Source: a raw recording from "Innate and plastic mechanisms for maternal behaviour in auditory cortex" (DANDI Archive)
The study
Virgin female mice can learn to retrieve isolated pups while co-housed with a mother and litter. The authors imaged calcium in excitatory or inhibitory neurons of female auditory cortex while playing tones, pup calls, and calls morphed to be faster or slower. They ask how far sensitivity to pup calls is innate and how experience and oxytocin shape it.

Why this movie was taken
It is one of many unedited recordings, collected to compare responses before co-housing, at first retrieval and 24 h later. This co-housed virgin (C57BL/6) is at the 24 h stage. Inhibitory neurons are imaged in vivo by two-photon microscopy; a cell brightens as calcium rises with firing. The indicator is not named. Calls with changed inter-syllable intervals were played; the session label includes 'p26', listed among the prototype calls, but sound times are not stored. One grey panel; raw frames 173-406 of 2020, at 3.9 per second (about 0.26 s apart), shown as 0 to 59.14 s. A 3-frame running mean (0.8 s) and slight spatial smoothing blur brief events. Contrast is fixed; motion and bleaching are uncorrected. Scale and orientation are unknown. The excerpt was not chosen for its content and may be uneventful.

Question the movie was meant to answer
Do inhibitory neurons in auditory cortex change their calcium signal while tempo-morphed pup calls are played, and if so which cells and when?

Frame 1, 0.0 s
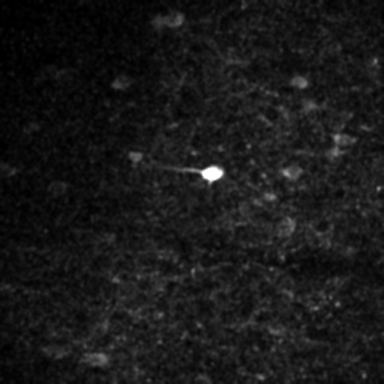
Auditory cortex here is a sparse set of inhibitory interneurons embedded in a mesh of their own dendrites and axons; the excitatory cells they control lie unlabelled in the dark gaps. Interneurons release GABA onto pyramidal cells and onto each other. In other auditory cortex studies, this inhibition sharpens when and to which sounds pyramidal cells fire, and its balance with excitation shifts as females learn to respond to pups. Spikes open voltage-gated calcium channels, so a cell's indicator brightens within a fraction of a second and fades more slowly as calcium is cleared. The experiment asks whether interneurons in this experienced virgin follow calls whose syllable spacing has been altered.

At the start, most of the roughly dozen visible interneurons sit at low calcium: their somata are only slightly brighter than the surrounding neuropil, and a few look like rings, as expected for an indicator kept out of the nucleus. One neuron is far brighter, filling its soma, a long dendrite-like process and a short stub. It may be firing strongly, but heavy indicator expression or an unhealthy, calcium-loaded state would look the same in a single frame. Its soma saturates the display, so only a large fall, or changes in its process, could reveal its activity.

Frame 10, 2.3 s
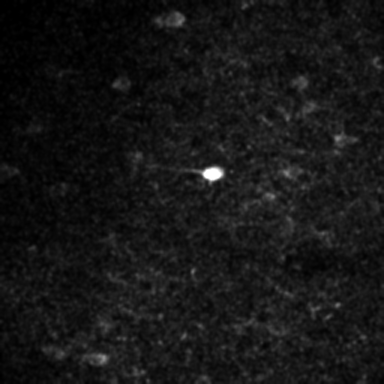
No interneuron shows a clear calcium response over these two seconds; the cortex has more probably shifted slightly in depth, so the imaging plane now cuts the same cells at a different level. Several somata fade gradually, including the small one near the far end of the bright neuron's process, while the uppermost cell looks fuller and a little brighter. The surrounding neuropil also swaps one set of fine neurites and puncta for another. Calcium clearance after firing could dim individual cells at this pace, but it would not replace the neurites around them or change the outlines of somata.

The bright neuron's soma stays saturated as its process dims. Falling calcium could do this, but so could a thin process slipping partly out of focus, so the process is a less reliable gauge of activity than I suggested earlier. A convincing response would be one soma brightening while its neighbours and local neuropil keep their shape.

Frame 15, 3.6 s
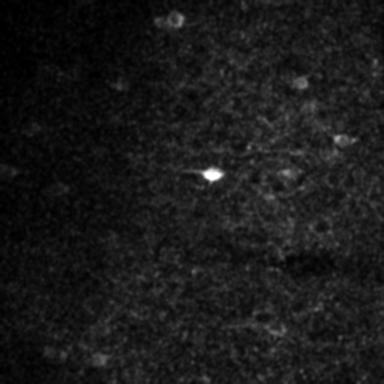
The interneurons still give no separable calcium response; the cortex keeps moving steadily through the imaging plane, which now reaches a different depth in each cell. The uppermost cell opens from a filled patch into a ring, and the interneuron farthest from it on the same side as the neuropil-rich region also gains a rim around a darker centre. Both are probably now cut through the nucleus, which excludes the indicator. Dark round gaps emerge in the neuropil, probably unlabelled somata, many likely pyramidal, or small vessels.

The bright neuron loses the far part of its process and the small cell beyond it disappears, while the segment near the soma persists, as expected if the process tilts out of the plane. Its soma narrows to a spindle and dims mainly along one side. Calcium normally evens out across a small soma well within a second, so this lopsided dimming fits a shifting section better than reduced firing.

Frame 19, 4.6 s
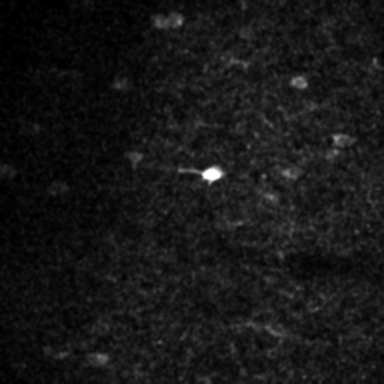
The cortex is probably sliding part of the way back toward its earlier depth, so interneurons re-enter the plane, and one of them may also be raising its calcium. The small ringed cell high on the neuropil-rich side brightens steadily from about 3.6 to 4.4 s and sharpens into a clean ring, while the soma nearest the bright neuron on that side barely changes and the uppermost cell dims. That selectivity fits calcium entering a spiking cell, although a better-centred section through it would also sharpen its rim.

Movement accounts for the rest. The small interneuron beyond the bright neuron's process returns within about half a second as a triangular soma with a short neurite, just as the proximal process strengthens and the bright soma regains a rounder outline. Neurites above it are exchanged for others and the round dark gap in the neuropil closes. The uppermost interneuron loses its strong ring while its neighbour becomes nearly as bright; opposite firing is possible, but their altered outlines favour a new section. The triangular cell's return also makes its earlier fading poor evidence of reduced activity.

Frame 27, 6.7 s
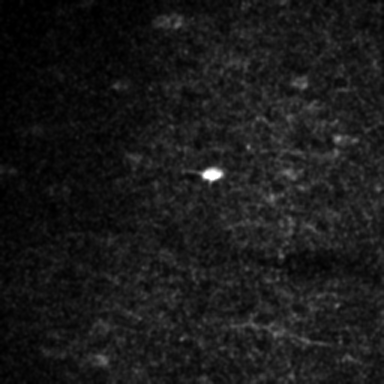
The small ringed cell on the neuropil-rich side fades gradually over these two seconds, keeping a recognisable ring to about 6.1 s, as calcium clearance after a burst would allow; no other interneuron gives a separable response. The cortex first seems to finish its partial return, then moves to another depth. By about 5.5 s the bright neuron's process again reaches almost to the small triangular interneuron, supporting the earlier reading of a return. Over the next second its far part fades along with that cell. The uppermost pair also loses contrast as its clean outlines break up.

As these somata fade, the neuropil gains fine neurites, and a fibre far below the bright neuron lengthens into a thin, continuous process. A calcium rise in neuropil could brighten such processes, and inhibition could quiet somata at the same time, but neither would erase outlines. The bright neuron's stub stays distinct, even slightly longer, as its main process dims, which is easier to explain by tilt than by a calcium fall throughout the cell. The fading somata therefore cannot be read as suppressed by sound, and the ringed cell's decline is only weakly separable from drift.

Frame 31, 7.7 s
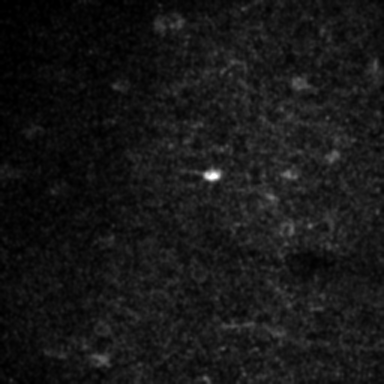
The interneurons still give no isolated calcium response. The cortex is probably moving to another depth, reversing part of the last interval's change: somata regain their outlines as fine neurites leave the plane. The uppermost pair resolves into two adjacent rings, and another small ringed cell becomes clear on the neuropil-rich side, consistent with sections through nuclei that exclude the indicator. Meanwhile the long fibre far below the bright neuron loses its outer half, and the thin neurites above that neuron fade.

The bright neuron's soma shrinks mostly within the first half second. Its lower stub vanishes as a short projection appears on the opposite side, and its upper part then falls below saturation while the lower part stays bright. Reduced firing could dim this cell, but would not exchange one projection for another. This second lopsided dimming strengthens the case for tissue movement, perhaps driven by the animal's body movements, though any smaller calcium change would be hidden beneath it.

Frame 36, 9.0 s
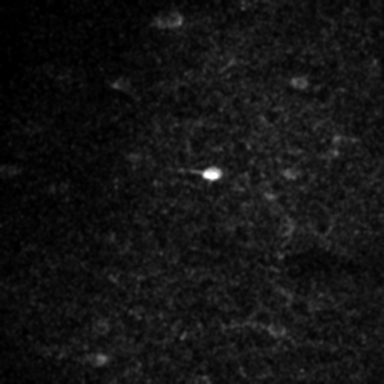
The interneurons still give no separable calcium response, and the cortex has probably moved back toward a depth sampled earlier. The bright neuron's soma regains most of its width within half a second. Its proximal process strengthens into a short beaded line by about 8.4 s, and its lower stub returns as the opposite projection disappears. A burst of firing could brighten soma and process together, but the swapped projections point to a new section through the same cell. By 9.0 s its upper soma has dimmed again while the lower part stays saturated.

Its neighbours change shape too. On the neuropil-rich side, one ringed soma gives way to a curved neurite. A small round cell shrinks to a spot as the tapering cell it touches re-enters the plane, so the two now look like one branching cell; two abutting interneurons lying at slightly different depths explain this better than any change in firing. Across the field, a small interneuron gains a tapering neurite. In the uppermost pair, one partner keeps a clear rim as the other fades. That contrast alone might suggest different activity, but not while the plane is moving.

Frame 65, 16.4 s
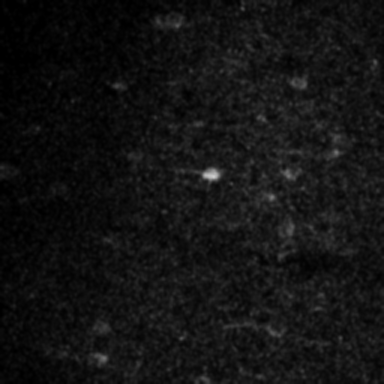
The bright interneuron now gives the best candidate yet for a fall in calcium, though tissue movement still explains it at least as well. Its soma drops below saturation by 10.2 s, recovers by 11.5 s, then dims again by 12.8 s and stays lower through 16.4 s. A pause in firing, with calcium pumped out over about a second, could produce that lasting decline. However, its main process fades with it and its soma outline changes, which points to a different section through the cell.

Other interneurons fit that reading. Near 11.5 s the touching pair on the neuropil-rich side, the small ringed cell above it, a faint soma between them and the uppermost right cell all brighten along with the bright neuron, then fade to varying degrees. Shared input could brighten several interneurons together, but these are mostly the cells that stood out in the opening seconds, so a brief return toward that depth is likelier. The curved neurite meanwhile gives way to a faint, ring-like soma. The long fibre stays recognisable, so the plane probably shifts only modestly. With no sound times, neither the brief recovery nor the decline can be tied to a call.

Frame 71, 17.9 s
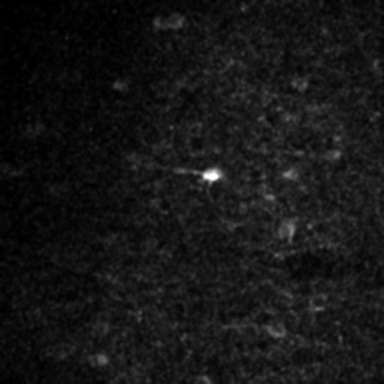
The bright interneuron now gives a candidate calcium rise, with soma, main process and lower neurite all strengthening together. Most of the change comes between 17.4 and 17.9 s, when the lower soma saturates again and the stub extends into a thin, curved neurite. A burst of spikes could raise calcium through soma and proximal dendrites this quickly, and the running mean would smear its onset.

A new section through the cell remains at least as likely. The upper soma stays dimmer than the lower part, and a neurite a few soma-widths long cannot have grown in half a second; it was dim or out of plane. Other interneurons change at the same moment: the nearer soma on the neuropil-rich side brightens by about a third, and the ring-like soma on the long fibre sharpens. The ringed soma farther down brightens from about 17.2 s, by nearly half, but mainly along one side of its rim. Calcium should spread through so small a soma, so that lopsidedness favours section over spiking, though some real activity could lie beneath it. The recovery also weakens the case that the bright neuron's earlier dimming was a lasting calcium decline.

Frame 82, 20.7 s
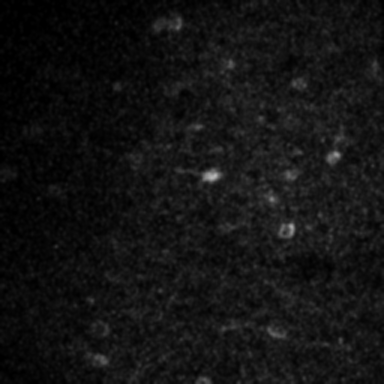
One interneuron now gives the first convincing calcium response: the ring-like cell on the long fibre. Its rim brightens sharply between 18.4 and 18.9 s, stays high to about 19.5 s, then fades almost to its starting level by 20.7 s. A fast rise and slower decay are what a short burst of spikes should produce, as calcium enters and is then pumped out. At its peak the soma stands about three times as far above the surrounding neuropil as before, far more than at any earlier depth. The adjoining fibre brightens with it, so the long fibre is probably this cell's own dendrite, filled by calcium during back-propagating spikes. The cell keeps its place and most somata nearer the bright neuron change little, so movement alone is unlikely.

The plane is not still, however. The bright neuron, dim again at 18.2 to 18.4 s, recovers by 18.9 s, perhaps from shared input, and a small round cell on the neuropil-rich side becomes clear in the same half second. The ringed soma farther down exchanges a bright side for a complete rim, and the bright neuron dims abruptly after 20.2 s as its lower neurite vanishes. Those changes suggest another depth shift. Without sound times, the burst may be call-evoked or spontaneous.

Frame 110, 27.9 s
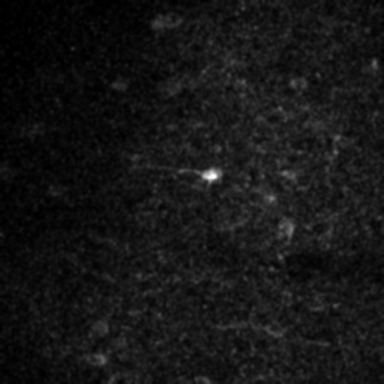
Two more interneurons give plausible calcium responses while the neuropil around them is steadier than it was ten seconds earlier. The small ringed cell high on the neuropil-rich side brightens from about 21.5 s, peaks near 23.0 s and is back to its starting level by 25.3 s, its ring staying in place. The small round cell, whose signal had dipped by 22.0 s, peaks with it at 23.0 s, more than doubling its height above the neuropil since 18.4 s. The tapering cell it touches then rises to a peak near 24.8 s and falls within half a second. The two somata between these cells and the bright neuron stay almost constant, so spiking in selected cells, driven by shared or successive inputs, is a reasonable reading.

Movement is not excluded. The ringed soma farther down loses its clear rim by 21.5 s, though it then changes little. The round cell brightens again near 24.6 and 26.1 s, opens into a ring by 26.6 s as its signal drops, and has nearly left the plane by 27.9 s. Two touching cells taking turns is also what a slowly tilting section would show. The bright neuron strengthens by 22.0 s as its lower stub reappears, which looks more like a changed section than a burst.

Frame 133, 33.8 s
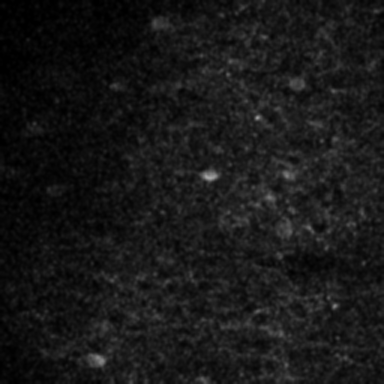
The bright interneuron probably slides through the imaging plane here, perhaps with a calcium transient superimposed. Its soma saturates within half a second, by about 28.4 s, stays high to about 30.0 s, then declines over roughly 3 s to its dimmest level yet. A fast rise and slow fall suit a burst followed by calcium clearance, but its lower stub and main process shorten and almost vanish during the decline, as they would on leaving the plane.

The tapering cell on the neuropil-rich side strengthens from about 28.9 s, is strongest around 30.0 to 30.7 s and fades in parallel. Shared input could drive both cells, yet it grows no brighter than it was in the opening seconds, and the small ringed cell above it rises and falls more weakly at the same time. The ringed soma farther down becomes a rounder disc and the long fibre breaks up by 33.8 s, again favouring drift.

Below saturation, the bright soma shows a crescent around a darker interior, probably its nucleus. If so, the indicator remains outside the nucleus, which weakens my early suggestion of an unhealthy cell.

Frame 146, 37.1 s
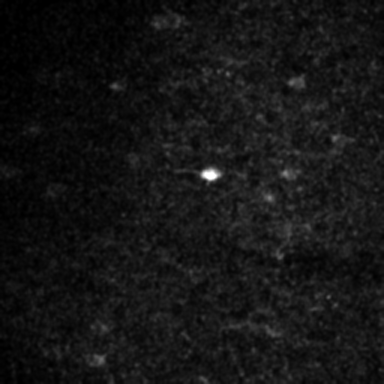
The bright interneuron looks as if it fires a burst, but a return of the plane to a depth where it is better centred explains this at least as well. Its soma stays dim until 34.8 s; its main process and lower neurite stand out by 35.3 s, and the soma saturates by 36.1 s. Both neurites then fade by 37.1 s while the soma stays bright. That order would suit a burst, because thin dendrites generally load and clear calcium faster than a soma. Yet the soma ends no brighter than at earlier moments when the surrounding neurites looked similar.

Other interneurons brighten with it. The uppermost right cell rises by more than half near 35.6 s, and the small ringed cell, the touching pair below it and the ringed soma farther down rise by a fifth or so, then most fall back by 37.1 s; only the two somata beside the bright neuron stay constant. Such a broad, brief change suits a passing depth, or activity shared across the network.

An earlier candidate lies elsewhere: the lowermost interneuron, far from the bright neuron, keeps its outline as it peaks near 34.3 s and fades by about 36 s. Neuropil around it brightens too, so its response is not secure.

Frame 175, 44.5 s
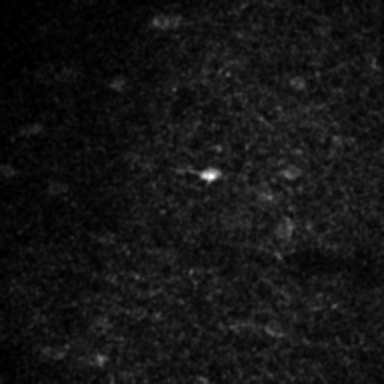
The tapering cell on the neuropil-rich side may fire here, but the plane also moves between it and the cell it touches. Its round neighbour lights up first, near 39.2 to 39.7 s, then fades as the tapering cell's soma and process become clearly brighter at 40.7 to 41.2 s. Successive bursts in adjoining interneurons are possible. A tilting section that leaves one soma for the other would look the same, and the pair has alternated before.

The bright neuron cannot show whether it fired too, because its soma is already saturated from about 36 s through 41 s. Its main process is only modestly stronger at 41.0 s. Soma and process are lower by 42.2 s as the tapering cell fades, which calcium clearance or a departing depth could both produce. The two somata between them and the long fibre change little through the rise, which argues against a large depth change, though neurites elsewhere sharpen at 41.0 s.

By 44.5 s drift is evident: the ringed soma farther down and the ring on the fibre reappear, and the bright neuron's lower stub broadens as its upper soma dims. The final fading is therefore not purely calcium clearance.

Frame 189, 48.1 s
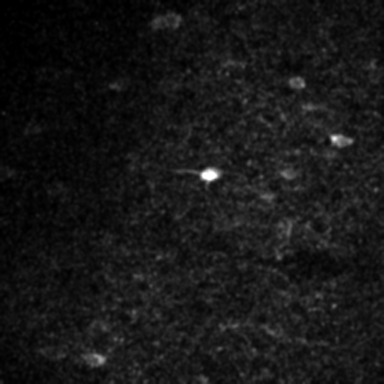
The tapering cell and the bright neuron rise together again, but so many other interneurons join them that the plane is probably returning to the depth of the opening seconds. The tapering cell is barely visible through 46.3 s, stands out by 46.9 s and keeps brightening to 48.1 s. The bright neuron's main process strengthens by 46.9 s, and its soma saturates broadly by 47.6 to 48.1 s. The small ringed cell above, my second responder, begins slightly earlier, near 46.3 s. A faint soma between it and the tapering cell, clear at the start of the recording and weak since, also returns.

The ringed soma farther down opens into a curved neurite, and the fibre lengthens, as a new section would show. Broad excitatory drive could raise these cells together, but would not change their outlines. The tapering cell does rise furthest, to well above its opening level, so calcium entry during spiking may add to the effect of depth.

The lowermost interneuron, far from the others, starts to brighten from about 47.6 s without changing shape. No cell has begun to fade, so clearance cannot yet be judged.

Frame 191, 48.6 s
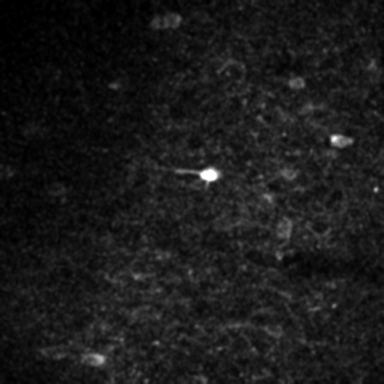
The lowermost interneuron gives one of the better calcium responses of the recording: it goes on brightening through 48.6 s as a compact soma of unchanged shape. The plane now resembles that of the opening seconds, when this cell was clearly dimmer, so depth alone does not account for its rise. Neuropil around it brightens too, as local synaptic input might cause, and that weakens the case somewhat.

The tapering cell levels off near its peak, strongest at the end facing the bright neuron, and the bright neuron stays saturated. Both were prominent at the opening depth, yet the tapering cell is now about half as bright again, which slightly favours raised calcium added to a recurring depth.

The plane still shifts. The opened soma farther down closes back into a ring, the nearer soma changes from a filled patch to a faint rim, and the long fibre loses its outer end. The bright neuron's main process strengthens and straightens as its lower stub changes from curved to straight. Continued spiking could load the dendrite with calcium, but the changed shapes suggest that more of it now lies in the plane. The small ringed cell above dims slightly, too little to call clearance.

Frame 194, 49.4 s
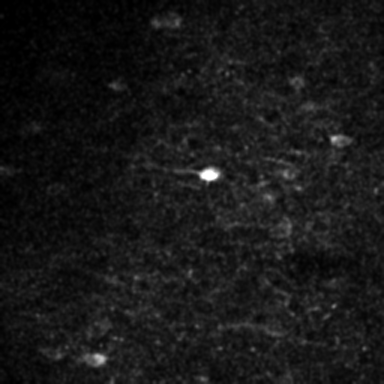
The tapering cell probably begins to clear calcium here as the lowermost interneuron reaches its own peak, so the two are not simply rising and falling with one depth change. The tapering cell loses about a quarter of its signal between 48.6 and 49.4 s while keeping its tapered outline, as expected once spiking stops and calcium is pumped out. The lowermost cell brightens to about 49.2 s and has barely started to fall, again with an unchanged outline. Separate bursts about three quarters of a second apart would produce that sequence; a tilt of the tissue could also shift one region before the other.

Drift still contributes. The bright neuron's main process fades and its lower stub shortens while its soma stays saturated. Thin streaks appear between it and the tapering cell by 49.2 s; they may be neurites entering the plane, or tissue smeared by rapid movement, since most run in one direction. The ringed soma farther down loses its clear rim, and the small ringed cell above the tapering one fades and becomes irregular. The tapering cell's decline therefore fits ending activity, but does not settle the choice between that and a passing depth.

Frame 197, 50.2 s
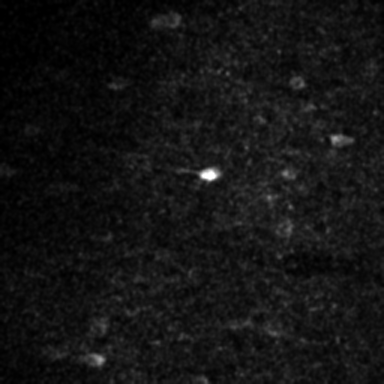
The lowermost interneuron now dims by about a quarter between 49.4 and 50.2 s while its shape hardly changes, giving its response the decay that calcium clearance predicts. Its rise took more than a second, so it probably reflects a train of spikes rather than one brief burst. The neuropil around it darkens as well, so part of this fall may still come from tissue movement.

The tapering cell keeps fading, but more slowly, with a sharper taper. A decline that flattens as it approaches a lower level is what calcium extrusion produces, although a section settling at one depth would also hold its signal steady.

The cortex is probably shifting depth again. Most of that change comes after 49.7 s: the thin streaks between the bright neuron and the tapering cell vanish, the curved neurites farther down fade, and the long fibre breaks into faint pieces. The small ringed cell above closes into a cleaner ring and the uppermost pair regains a clear rim, as new sections through those cells would show. The bright neuron's upper soma drops below saturation while the lower part stays bright, and its stub fades to an oblique trace, a lopsided dimming that favours movement over a pause in firing.

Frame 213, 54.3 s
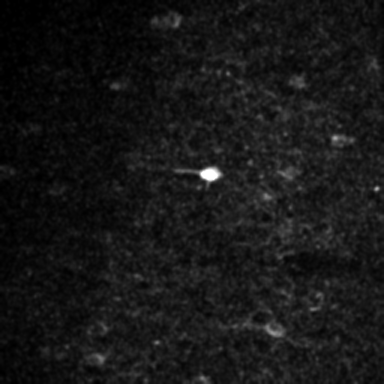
The first responder, the ring-like cell on the long fibre, raises its calcium again, and this is the second time it has done so with its dendrite. It stays a faint partial arc through 53.5 s; by 54.3 s its rim has roughly doubled in brightness and is almost closed, with the adjoining fibre brighter beside a dark round gap, perhaps an unlabelled soma. A burst of spikes fits this speed. The plane is moving, but the cell was much dimmer at earlier moments when the surrounding neurites looked most alike, for example near 48 s, so a recurring depth alone is unlikely.

The bright neuron wavers throughout, dimming near 50.7 s, recovering, falling to its weakest here at 53.5 s and saturating broadly by 54.3 s with its main process and lower stub stronger. Most other cells also dip at 53.5 s and recover to their usual levels, so a brief slip out of plane and back explains them. Only the first responder clearly overshoots. Shared input could have driven it and the bright neuron together, but saturation prevents a test.

A curled neurite sharpens near the ring, and neuropil brightens slightly. The tapering cell, fading since about 51.5 s, recovers only partly.

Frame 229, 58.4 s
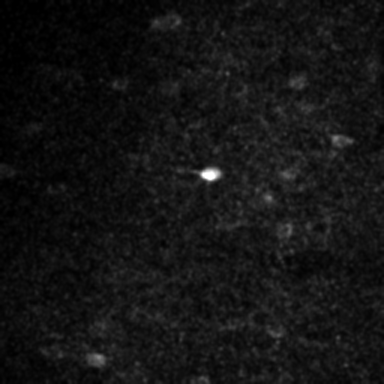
The ring-like first responder probably clears calcium after its rise at 54.3 s, but the plane leaves that depth too. It stays near its peak to 54.5 s and loses most of its extra signal by 55.6 s while the arc holds its place, as calcium extrusion would produce. The curled neurites beside it persist to 55.6 s, so this fading is good evidence for clearance. A small, brief return near 56.6 to 57.1 s could be a few more spikes or a shift in section. The neurites are gone by about 57.1 s, and the fibre and its adjoining dark gap blur by 58.4 s.

The tapering cell peaks near 57.1 to 57.6 s, then fades. Its round neighbour, seen as a spot just below it, and the faint soma above return at the same time, and the bright neuron is at its broadest saturation from 55 to 57.6 s. These are cells prominent in the opening seconds and again near 48 s, so a recurring depth explains the tapering cell's rise better than a burst.

By 58.4 s the bright neuron's upper soma, process and stub all dim, while a diffuse patch between it and the ring resolves into a ringed soma and the lowermost cell fills in. That mixture favours a new section over a pause in firing.

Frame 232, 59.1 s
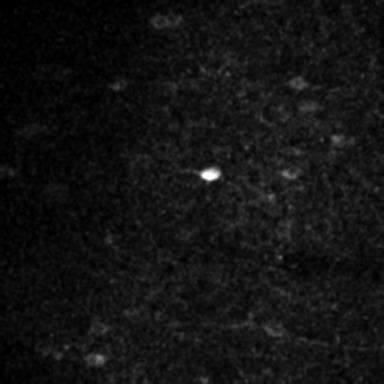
The cortex is probably shifting depth once more, and no interneuron gives a separable calcium response as the excerpt ends. The tapering cell fades steadily and by 59.1 s has lost most of its outline, leaving a small spot. Calcium clearance could dim it at this pace, but the nearer soma between it and the bright neuron opens from a patch into a rim, while the ringed soma farther down loses its rim. The uppermost pair also separates into two rings, as new sections through nuclei would show.

The long fibre becomes continuous again and extends past the first responder, whose arc sharpens with it without brightening. That cell is thus back in view at its resting level, well below its 54.3 s peak, which supports the earlier reading of clearance. The bright neuron's saturated zone shrinks almost to nothing by 58.9 s and returns by 59.1 s, with its process thin throughout; so brief a dip and recovery favours movement.

Across the excerpt, a few interneurons plausibly fired, the first responder and the lowermost cell most convincingly, though none while the plane was fully still. Whether altered syllable spacing drives them cannot be judged without motion correction and sound times.

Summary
Auditory cortical interneurons release GABA onto pyramidal cells and onto each other, shaping when and to which sounds pyramidal cells fire. Their spikes admit calcium, which brightens the indicator quickly and then clears more slowly. Here about a dozen or more interneurons, mostly dim, lie in a mesh of neurites. One far brighter neuron often saturates the display.

Tissue movement pervades the record. Sideways drift is only about a tenth of a soma width, but somata keep alternating between filled and ringed sections while the bright neuron's processes come and go, so the plane mainly changes depth. A few cells nevertheless rise above what depth predicts. The ring-like cell on the long fibre does so at 18.4 to 20.7 s and again from 54.0 to 55.6 s, and the lowermost interneuron from 47.6 to 50.2 s. Weaker candidates are the small ringed cell near 4.4 s and at 21.5 to 25 s, and the small round cell near 23 s. The tapering cell and the bright neuron rise together near 29 to 30 and 47 to 48.6 s, and the tapering cell again near 41 and 57 s, largely as depths recur.

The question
This movie answers only partly whether interneurons change their calcium signal, and not at all whether altered call tempo drives those changes. The ring-like cell is the best case: it roughly triples its height above the neuropil within half a second, decays over about 1.5 s, brightens its own dendrite, and was far dimmer whenever the surrounding neurites looked similar. The lowermost cell also passes that comparison near 49 s. The tapering cell passes it only near 48.5 s, and by less; at 30 and 57 s it is about as bright as depth predicts. The bright neuron never passes it and saturates, so it is a poor reporter. Neuropil pattern is an imperfect gauge of depth, and without sound times even true transients could be spontaneous.

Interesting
1. The two most convincing responders rise at different times, about 19 and 54 s for one and 49 s for the other, rather than together. Interneurons here may be recruited sparsely, each by its own inputs, instead of by one shared wave. Confidence is low with so few events. Multi-plane imaging with a calcium-insensitive second label and stored sound times would show whether each follows particular calls.

2. The plane moves in depth throughout, and several apparent joint rises accompany it. Axial shifts of several microns are known in behaving mice (PMC7318612), and arousal and locomotion alter the activity of somatostatin interneurons in auditory cortex (PMC10216262), so the animal's own behaviour might move the tissue and change firing together. That depth shifts occur is fairly certain; their cause is a guess. Video of face and body, aligned to motion-corrected calcium with and without sound, would test it.

3. The bright neuron outshines its neighbours throughout, yet near 33.8 s its signal forms a crescent around a darker interior. What appears to be the same neuron, with the same process, is also the brightest cell in another recording of this mouse made when she had just begun to retrieve pups. It is therefore probably a strongly expressing or persistently active interneuron rather than a dying cell. Confidence is moderate. Unsaturated imaging, a targeted electrical recording and later subtype staining would distinguish these.

